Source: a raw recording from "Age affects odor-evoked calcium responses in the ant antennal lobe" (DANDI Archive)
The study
The authors image calcium in the antennal lobe of living clonal raider ants (Ooceraea biroi), about two weeks old (nurse-like) or two months old (forager-like), to ask whether odour coding differs with age. Ants receive five general odorants, two alarm pheromones or paraffin oil solvent; odours are at 3% or 48%.

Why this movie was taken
It is one trial of that collection, not chosen for what it shows and possibly uneventful. A 60-day-old worker receives 48% 4-methyl-3-heptanone (alarm pheromone), triggered from 2.4 to 7.4 s. GCaMP6s reports calcium in Orco-positive olfactory sensory axons in the glomeruli. Right lobe; up is lateral, right anterior, though the picture may be rotated or mirrored. Top row: mean of 4 planes 25-70 µm deep; bottom: mean of 4 planes 85-130 µm deep. Left: fluorescence. Right: dF/F against the first 3 volumes (dark grey no change, brighter a rise, black a fall). Two-photon, 40 volumes 1.21 s apart, 0 to 47.18 s; 0.385 µm per pixel. Only 8 of 33 planes are used, so some glomeruli are missed. Planes are aligned in x and y only: depth shifts can cause flicker or mottling, and bleaching slow dimming.

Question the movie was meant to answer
Does calcium change in the antennal lobe around this odour presentation and, if so, where, when and for how long?

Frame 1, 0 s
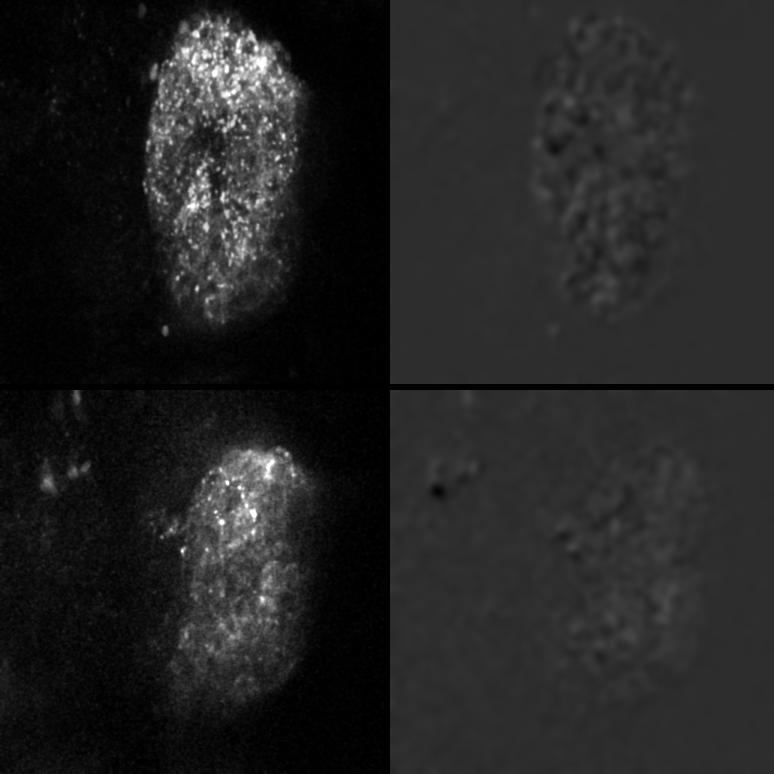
The antennal lobe is the ant's first odour-processing centre. Olfactory sensory neurons in the antenna detect odorants with a tuned receptor paired with the co-receptor Orco, and send axons into the lobe. In insects generally, axons carrying the same receptor converge on one glomerulus, where they excite projection neurons and local interneurons; clonal raider ants have roughly 500 glomeruli. When spikes reach these axon terminals, calcium enters through voltage-gated channels and drives transmitter release, so GCaMP6s here reports sensory input to the lobe rather than its output. The experiment will ask which terminals 4-methyl-3-heptanone recruits in an old, forager-like worker. Earlier work in this species found that alarm pheromones activate only a few glomeruli, so a response could be small and local.

The odour has not yet been triggered, and the axons are at baseline. GCaMP6s fills the shallow neuropil with bright puncta, probably axon varicosities, densest toward one end; deeper, the signal is dimmer and smoother, with a few bright puncta. This resting brightness reflects reporter level and axon density as well as calcium. The dF/F maps stay near zero, and their fine mottling, in a volume that belongs to its own baseline, is most simply slight tissue movement. No glomerulus stands out as active.

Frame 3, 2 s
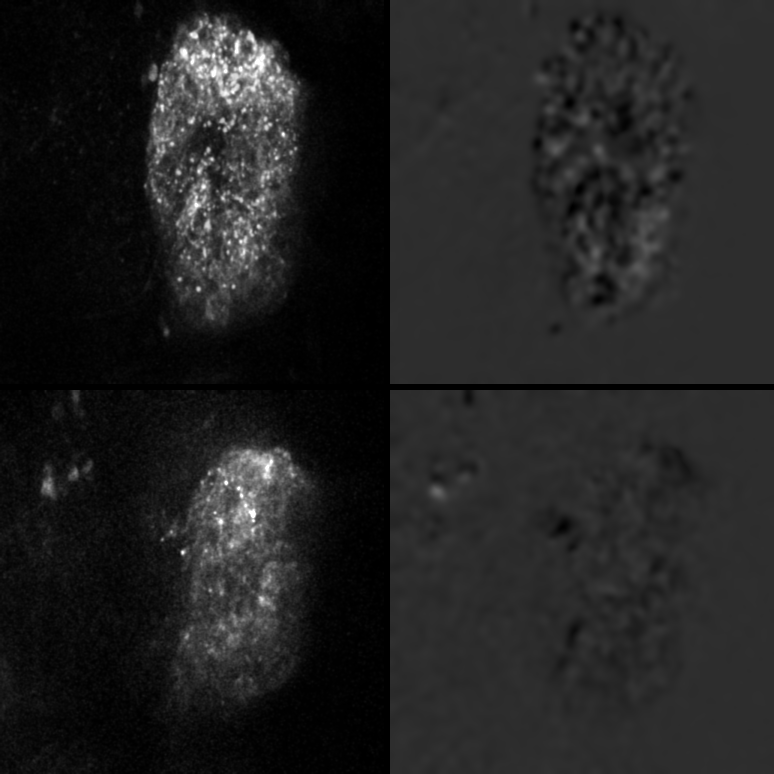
The sensory axons show no convincing odour response yet. This volume falls at about the moment of the trigger, and odorant must still reach the antenna and drive receptor neurons before calcium can rise in their terminals.

Instead, the brain has probably shifted slightly in depth. The shallow neuropil is now finely mottled with rises and falls side by side, its puncta have a changed pattern, and small bright bodies outside the lobe also change. Haemolymph pumping or muscle contraction could move the tissue this way, carrying different varicosities into each plane. A glomerulus responding to odour should instead brighten as a compact patch and stay bright over several volumes.

One shallow flank, near the dimmer end of the lobe, dipped at 1 s and is now slightly raised. Because all three volumes form the baseline, a fall in one forces a relative rise in another, so this is weak evidence for calcium entry. The deeper axons stay near baseline.

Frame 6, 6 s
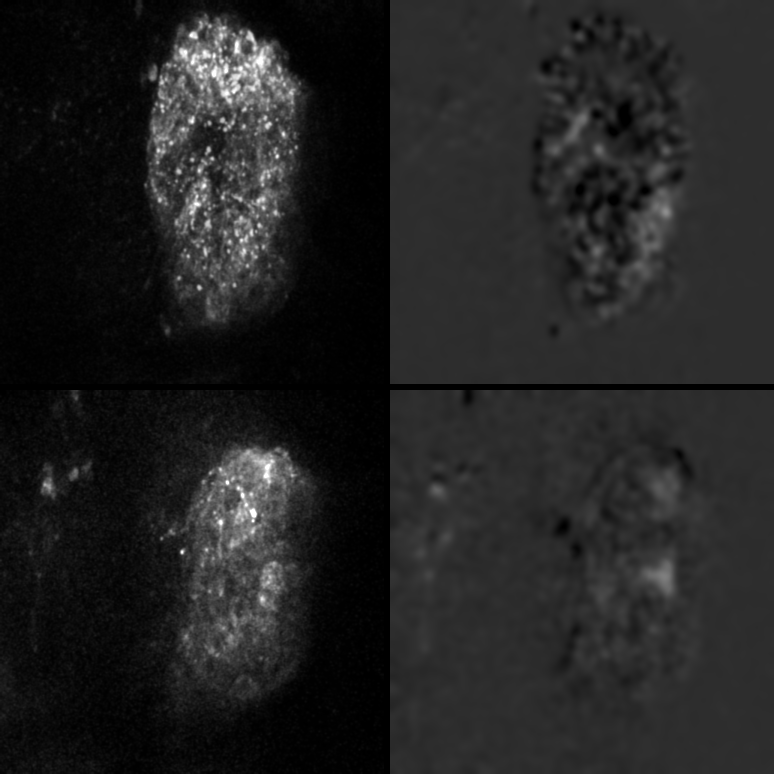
Calcium is now probably rising in a small group of sensory terminals deep in the lobe, the first convincing candidate for a response to the alarm pheromone. A compact patch on one deep flank, about midway along the lobe, is absent at 4 s, faint at 5 s and clear by 6 s, when its axons are also brighter in the raw fluorescence. A weaker, broader rise appears at 6 s near the brighter end. The patch strengthens while bodies outside the lobe barely change, which favours calcium entry over a depth shift. The lag after the trigger probably combines odour delivery, the build-up of receptor-neuron firing and GCaMP6s's slow rise. Most deep neuropil stays near baseline, as expected if few receptor types detect this odorant.

The raised shallow flank has persisted and strengthened, but it began before odour could plausibly arrive, so movement may contribute. The surrounding shallow mottling still looks like displaced varicosities.

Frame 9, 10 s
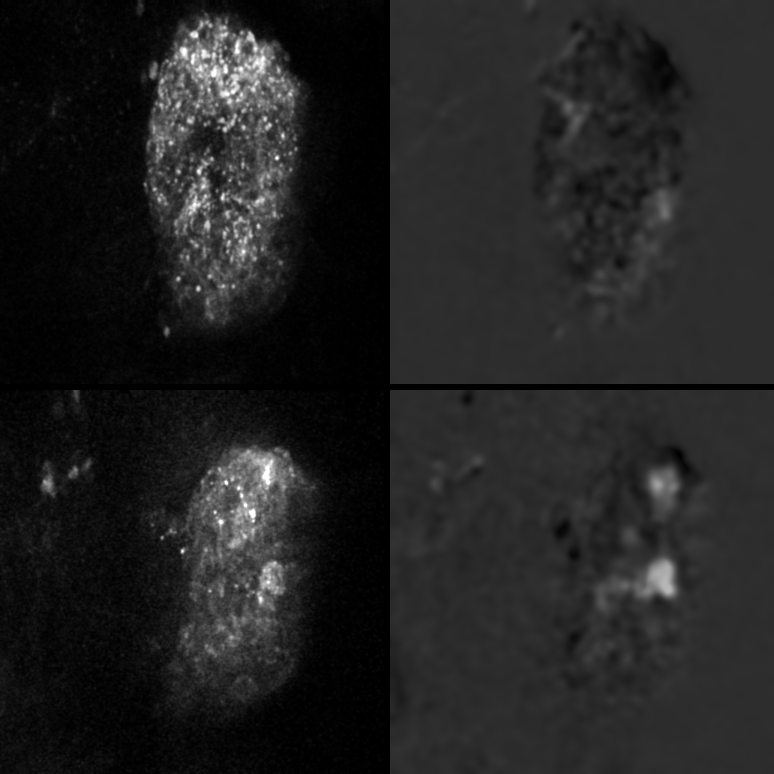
Two groups of sensory terminals deep in the lobe now carry a strong calcium rise, so the alarm pheromone is probably driving a few glomeruli. The flank patch brightens quickly by 7 s, then more slowly to 10 s. The broad rise near the brighter end condenses into a second compact patch by 7 s and persists, which makes it a better candidate than it was at 6 s. Both also brighten in raw fluorescence, while most deep neuropil stays near baseline. A weaker band runs from the flank patch into the lobe, perhaps from neighbouring glomeruli or incoming axons.

Calcium stays high after the trigger ends at 7.4 s. Lingering odorant, continued receptor-neuron firing or GCaMP6s's slow decay could each explain this.

In the shallow planes, the mottling fades, suggesting the tissue has moved back towards its baseline depth. The raised flank shrinks to a small spot, so much of its earlier breadth was probably movement; the remaining spot, and a thin branched rise on the opposite side, could be genuine activity.

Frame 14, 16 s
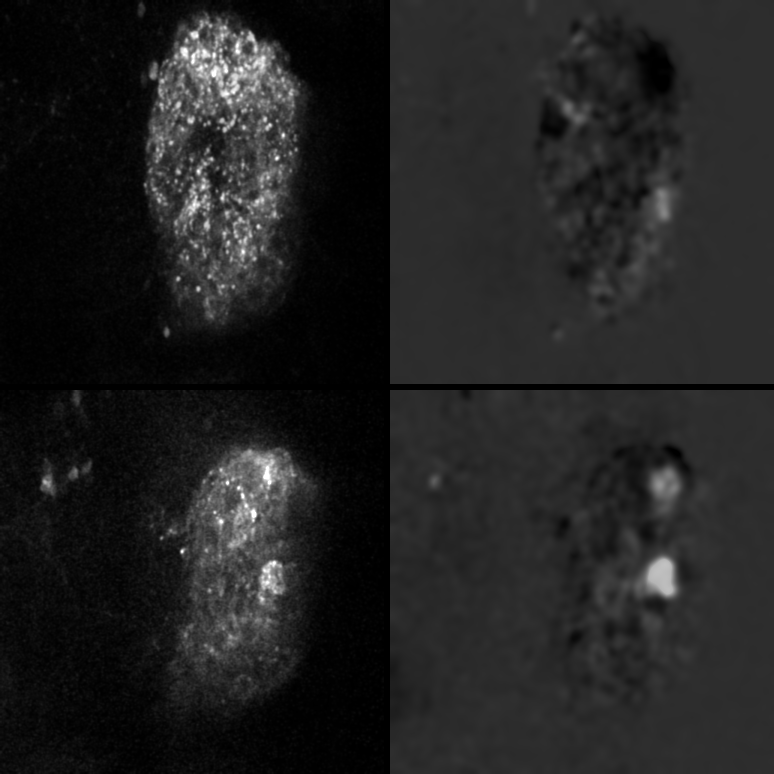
The flank group of deep sensory terminals is still gaining calcium at 16 s, over 8 s after the trigger ended: its fluorescence has climbed from about 60% above baseline at 10 s to about 85%. GCaMP6s usually decays within a few seconds, so slow sensor decay cannot explain a continuing rise. Lingering odorant or prolonged receptor-neuron firing is more likely, perhaps with slow calcium clearance from the terminals.

The second group, near the brighter end, holds steady at nearly 40% above baseline. The band running inward from the flank patch fades, from about 15 to 10%. Activity is therefore concentrating in two compact groups, as the weaker input declines.

In the shallow planes, the small flank spot persists, making genuine activity more plausible. Two compact areas darken progressively, one near the brighter end and one beside the thin branched rise. The larger, near the brighter end and about 20 µm across, began to fall at 5 to 6 s, together with the deep rise, and has now lost about a fifth of its resting fluorescence. Its fall is smooth and equal in puncta and background, which favours a real loss of resting calcium. Its axons could be losing calcium through presynaptic inhibition, or the odorant could suppress their receptor neurons directly; slow local deformation is not excluded.

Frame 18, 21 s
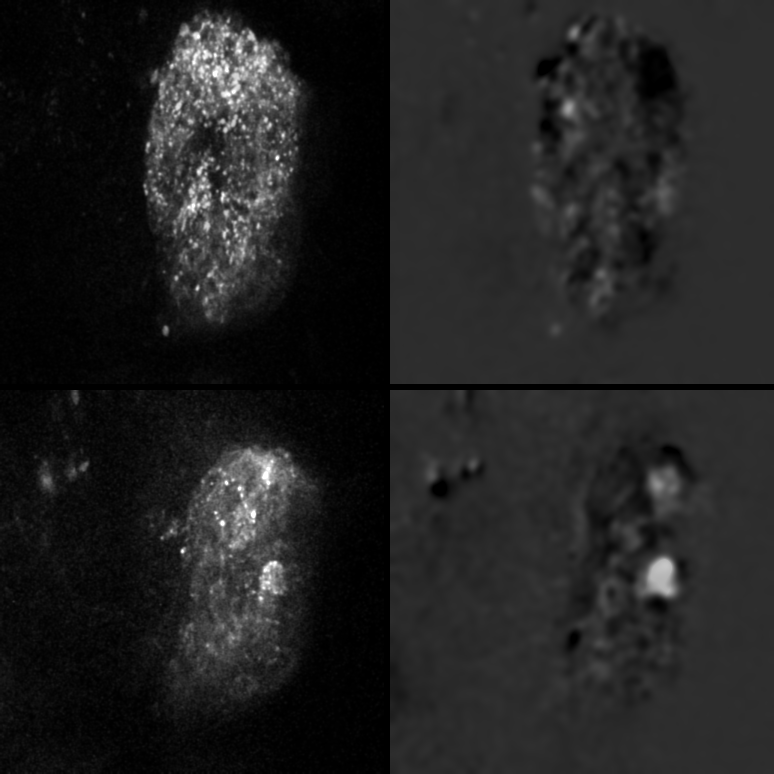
The dominant group of deep sensory terminals still holds high calcium at 21 s, more than 13 s after the trigger ended. Its patch keeps nearly the same place and strength in dF/F, and its axons remain bright in raw fluorescence. The second deep group also persists, though it has begun to weaken, from about 38 to 31% above baseline. Such persistence suggests that receptor neurons are still being driven, probably by odorant lingering around the antenna or released slowly from the cuticle. Sustained firing without odorant is possible too: in flies, strong odour pulses prolong receptor-neuron firing beyond the pulse, and lingering odour and slow intracellular signalling could not be told apart there either (PMC4994068).

The tissue has probably shifted again between 17 and 19 s: bodies outside the deep lobe turn from near baseline to clearly dark, and shallow mottling then coarsens. Both deep patches survive this shift, which strengthens the case for calcium.

The shallow flank spot fades as the tissue shifts, so it may have been partly displaced varicosities, and the branched rise shrinks to a small point. The large dark area near the brighter end instead stays about a fifth below baseline right through the shift. That makes a real fall in its axons' resting calcium, by inhibition or reduced firing, more likely than movement.

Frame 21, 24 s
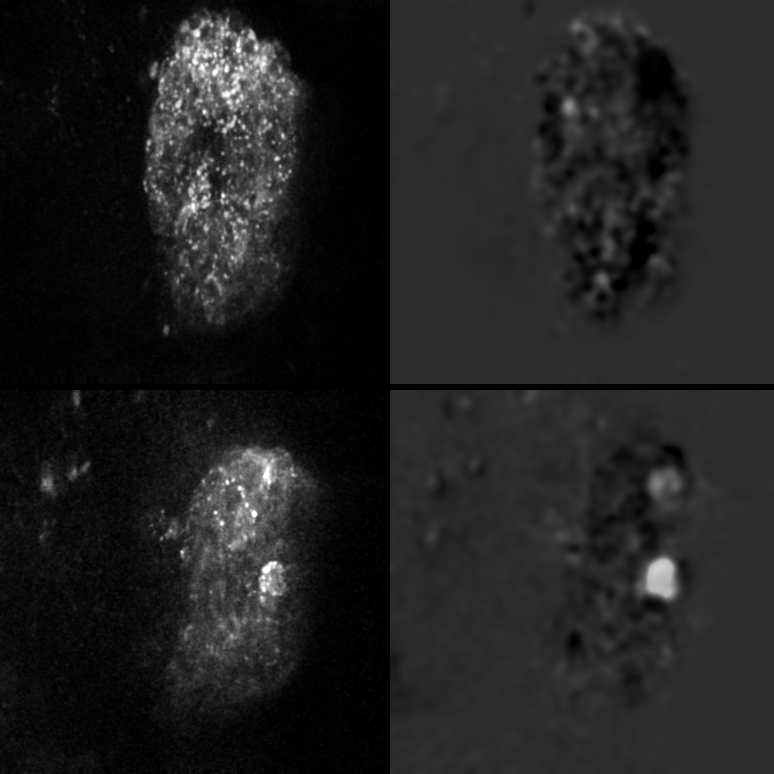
The dominant group of sensory terminals reaches its highest calcium so far at 24 s, more than 16 s after the trigger ended: its fluorescence is now nearly double baseline, up from about 80% above it at 21 s. A rise this late needs continuing receptor-neuron drive rather than slow sensor decay. The second group, near the brighter end, remains active but dims slightly, so the two inputs diverge. In raw fluorescence the dominant group looks granular and is brightest along one side, an arc of terminals rather than an even patch. In honeybees, sensory axons of most tracts end in the outer shell of each glomerulus and leave the core free (PMC3807565), so this outline would fit a single glomerulus, although a slight depth change could also expose it.

Bodies outside the deep lobe return almost to baseline while both patches stay, again favouring calcium over movement.

Shallow axons along the flank toward the dimmer end darken progressively, and the deep background dims slightly. Lateral inhibition or reduced receptor-neuron firing could contribute, but the patchy, puncta-scale pattern there points more to uneven tissue displacement, with some bleaching. The compact dark area near the brighter end, by contrast, barely changes.

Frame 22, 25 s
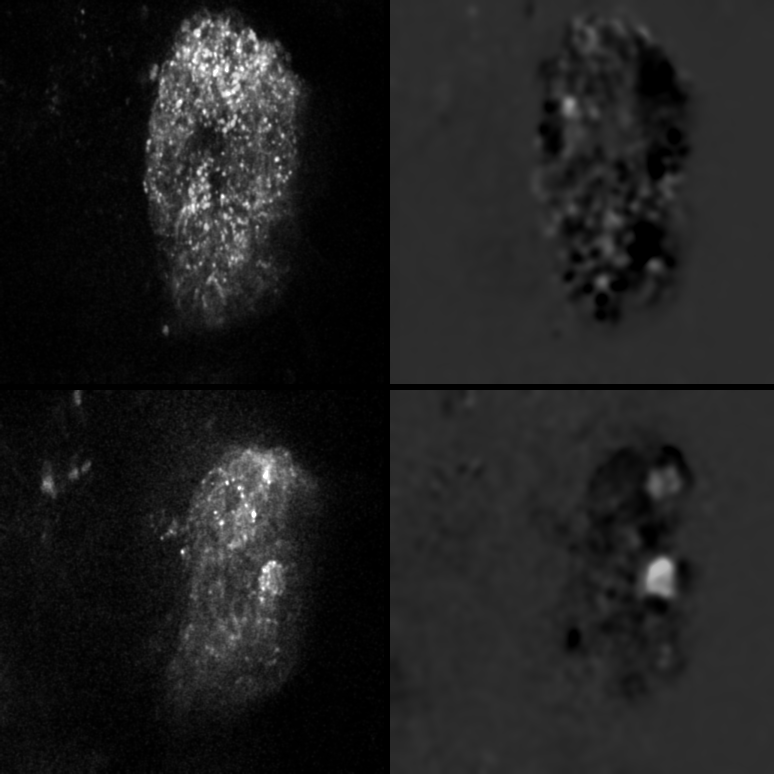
The dominant group of sensory terminals still holds high calcium at 25 s, nearly 18 s after the trigger ended, but it loses about a third of its signal in a single volume, from nearly double baseline to about 64% above it. Both halves fall, the half toward the dimmer end of the lobe proportionally more. The second group also drops, from about 28 to 17%. The rest of the deep lobe loses only about five points.

This could be the start of recovery, as odorant clears and receptor neurons fire less; a fall this fast is near the limit of what GCaMP6s can follow. Tissue movement is the alternative, because shallow mottling coarsens in the same volume, with dark spots beside bright ones, and darker margins sharpen around both deep patches. However, the deep neuropil around the patches keeps nearly the same pattern as at 24 s, and bodies outside the lobe stay near baseline, so a depth shift alone does not easily explain so large a fall. The margins could look like lateral inhibition, but their appearance along with the mottling makes them weak evidence for it. One volume cannot separate these; a true decline should persist once the tissue settles.

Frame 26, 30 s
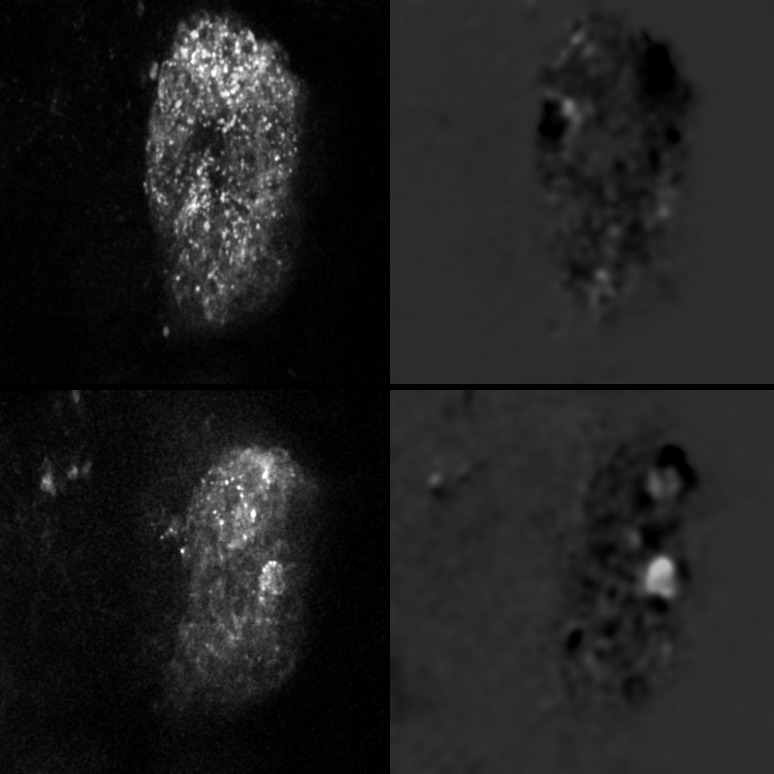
The dominant group of sensory terminals still holds raised calcium at 30 s, almost 23 s after the trigger ended, but at the lower level reached at 25 s. The shallow mottling largely fades by 27 s without the patch regaining its earlier brightness; it stays at about 57 to 69% above baseline, against nearly double at 24 s. Movement that settles should have let the signal rebound, so a real, partial fall in receptor-neuron drive now looks more likely, though a lasting local shift is not excluded. The second group weakens further, to about 12%, so its receptor neurons are probably losing drive sooner, perhaps because they are less sensitive to the remaining odorant.

A dark cap beside the second group deepens abruptly from 28 to 29 s and stays dark at 30 s. Lateral inhibition of neighbouring axons could lower their calcium, but part of this edge was already dark at 2 s, before any response, and bodies outside the lobe go from dark at 27 s to slightly bright at 30 s. Local deformation is therefore the likelier cause.

In the shallow planes, the two compact dark areas outlast the mottling. The one near the brighter end has stayed within a few points of the same level since 13 s, which makes a real fall in resting calcium there more plausible than slow displacement.

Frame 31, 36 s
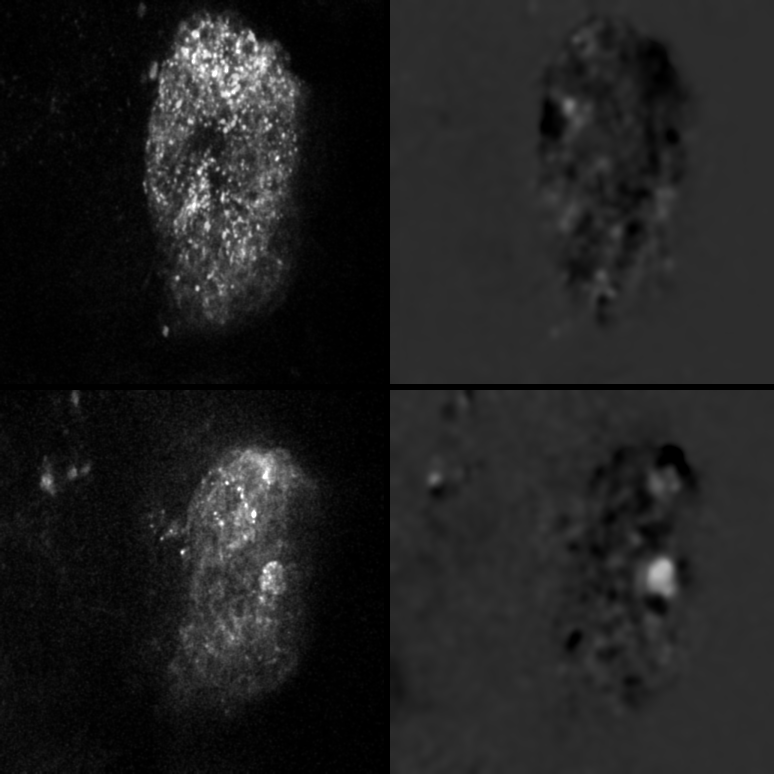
The dominant group of sensory terminals still holds raised calcium at 36 s, almost 29 s after the trigger ended. Its dF/F patch and granular outline in raw fluorescence keep nearly the same place and strength as at 30 s, so its receptor neurons are probably still being driven by remaining odorant or firing persistently. The second group stays weakly active, at about 10 to 14% above baseline, with no further dimming. No new compact patch appears, so the input remains confined to these few glomeruli.

The dark spot bordering the dominant patch, toward the lobe's dimmer end, is hard to read as inhibition: at 33 s, a body outside the lobe shows a similar bright-dark pair, pointing to small displacement. The dark cap beside the second group lies on the opposite side, so a uniform shift would not explain it, but local deformation could.

In the shallow planes, the large dark area near the brighter end becomes paler and more diffuse, from about 25% below baseline at 30 s to 18% at 36 s, while the smaller one on the opposite flank persists. This partial recovery would fit inhibition or suppressed firing that eases as the odorant's effect wanes, but slow drift of the tissue could also cause it.

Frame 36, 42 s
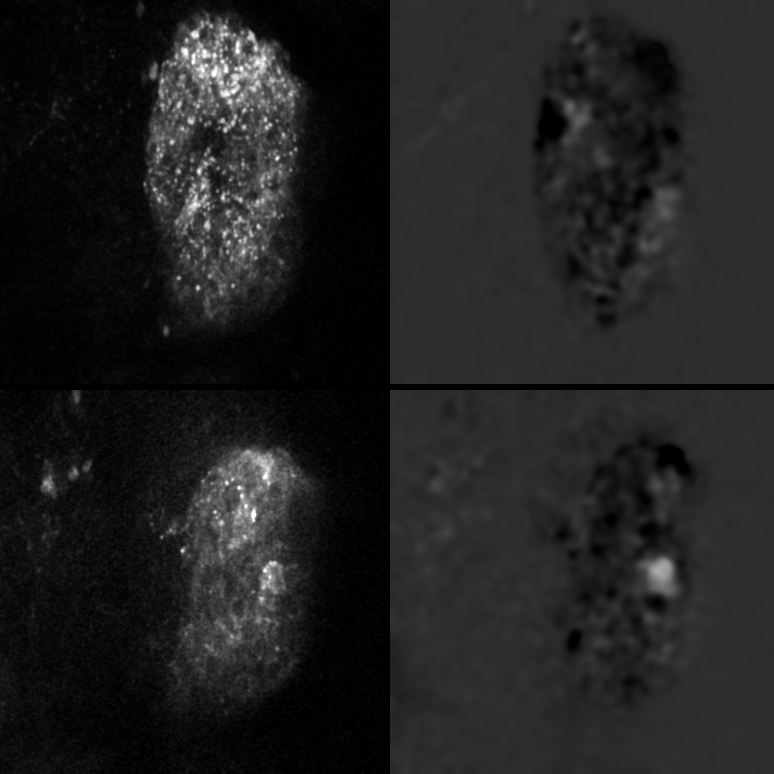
The dominant group of sensory terminals still holds raised calcium at 42 s, almost 35 s after the trigger ended, but it is now weaker than at 36 s, having fallen from about 56 to 46% above baseline, mainly in a drop at 41 s. Its granular outline fades in raw fluorescence, mainly in the half toward the lobe's dimmer end. The second group weakens further, to about 6% above its own baseline, although it still stands out from deep neuropil that has itself dimmed. Both are probably recovering slowly as receptor-neuron drive falls, though movement and bleaching may contribute.

Bodies outside the deep lobe turn dark at 38 to 39 s and return close to baseline by 41 to 42 s. The dominant patch persists throughout, as does the dark cap beside the second group. The cap is therefore harder to blame on displacement of the whole brain; reduced resting calcium or local deformation remains possible.

In the shallow planes, a broad flank rise toward the dimmer end appears abruptly at 42 s as the mottling changes. Its similarity to the early flank rise, without a new odour pulse, supports movement as the main cause of both.

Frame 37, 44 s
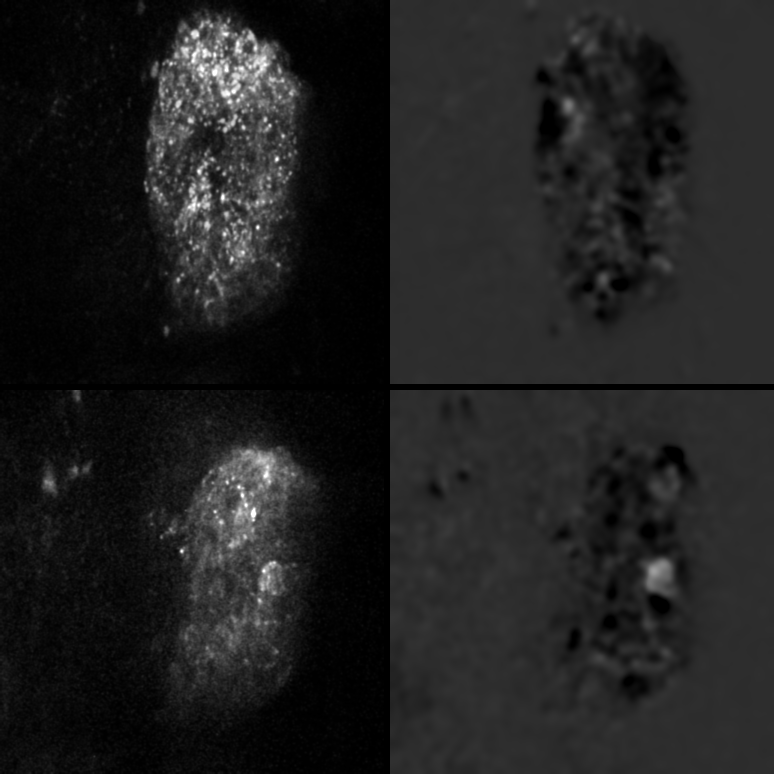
The dominant group of sensory terminals is still active at 44 s, more than 36 s after the trigger ended, but its calcium signal keeps falling, from about 46% above baseline at 42 s to 36%. Its half toward the lobe's dimmer end fades most, leaving a granular arc on the other side in raw fluorescence. The second group is unchanged at about 6% above baseline, a small, weak patch beside its dark cap. Falling receptor-neuron drive would explain the continuing decline, but the tissue also moves in this volume, so part of the latest step could be displacement.

The brain has shifted again: bodies outside the deep lobe turn from slightly bright to dark, and the dark spot bordering the dominant patch deepens in the same interval, which argues against reading that spot as inhibition. In the shallow planes, the broad flank rise breaks up into small spots by the next volume. Sensory input this brief is possible, but the simultaneous change in mottling makes displaced varicosities more likely.

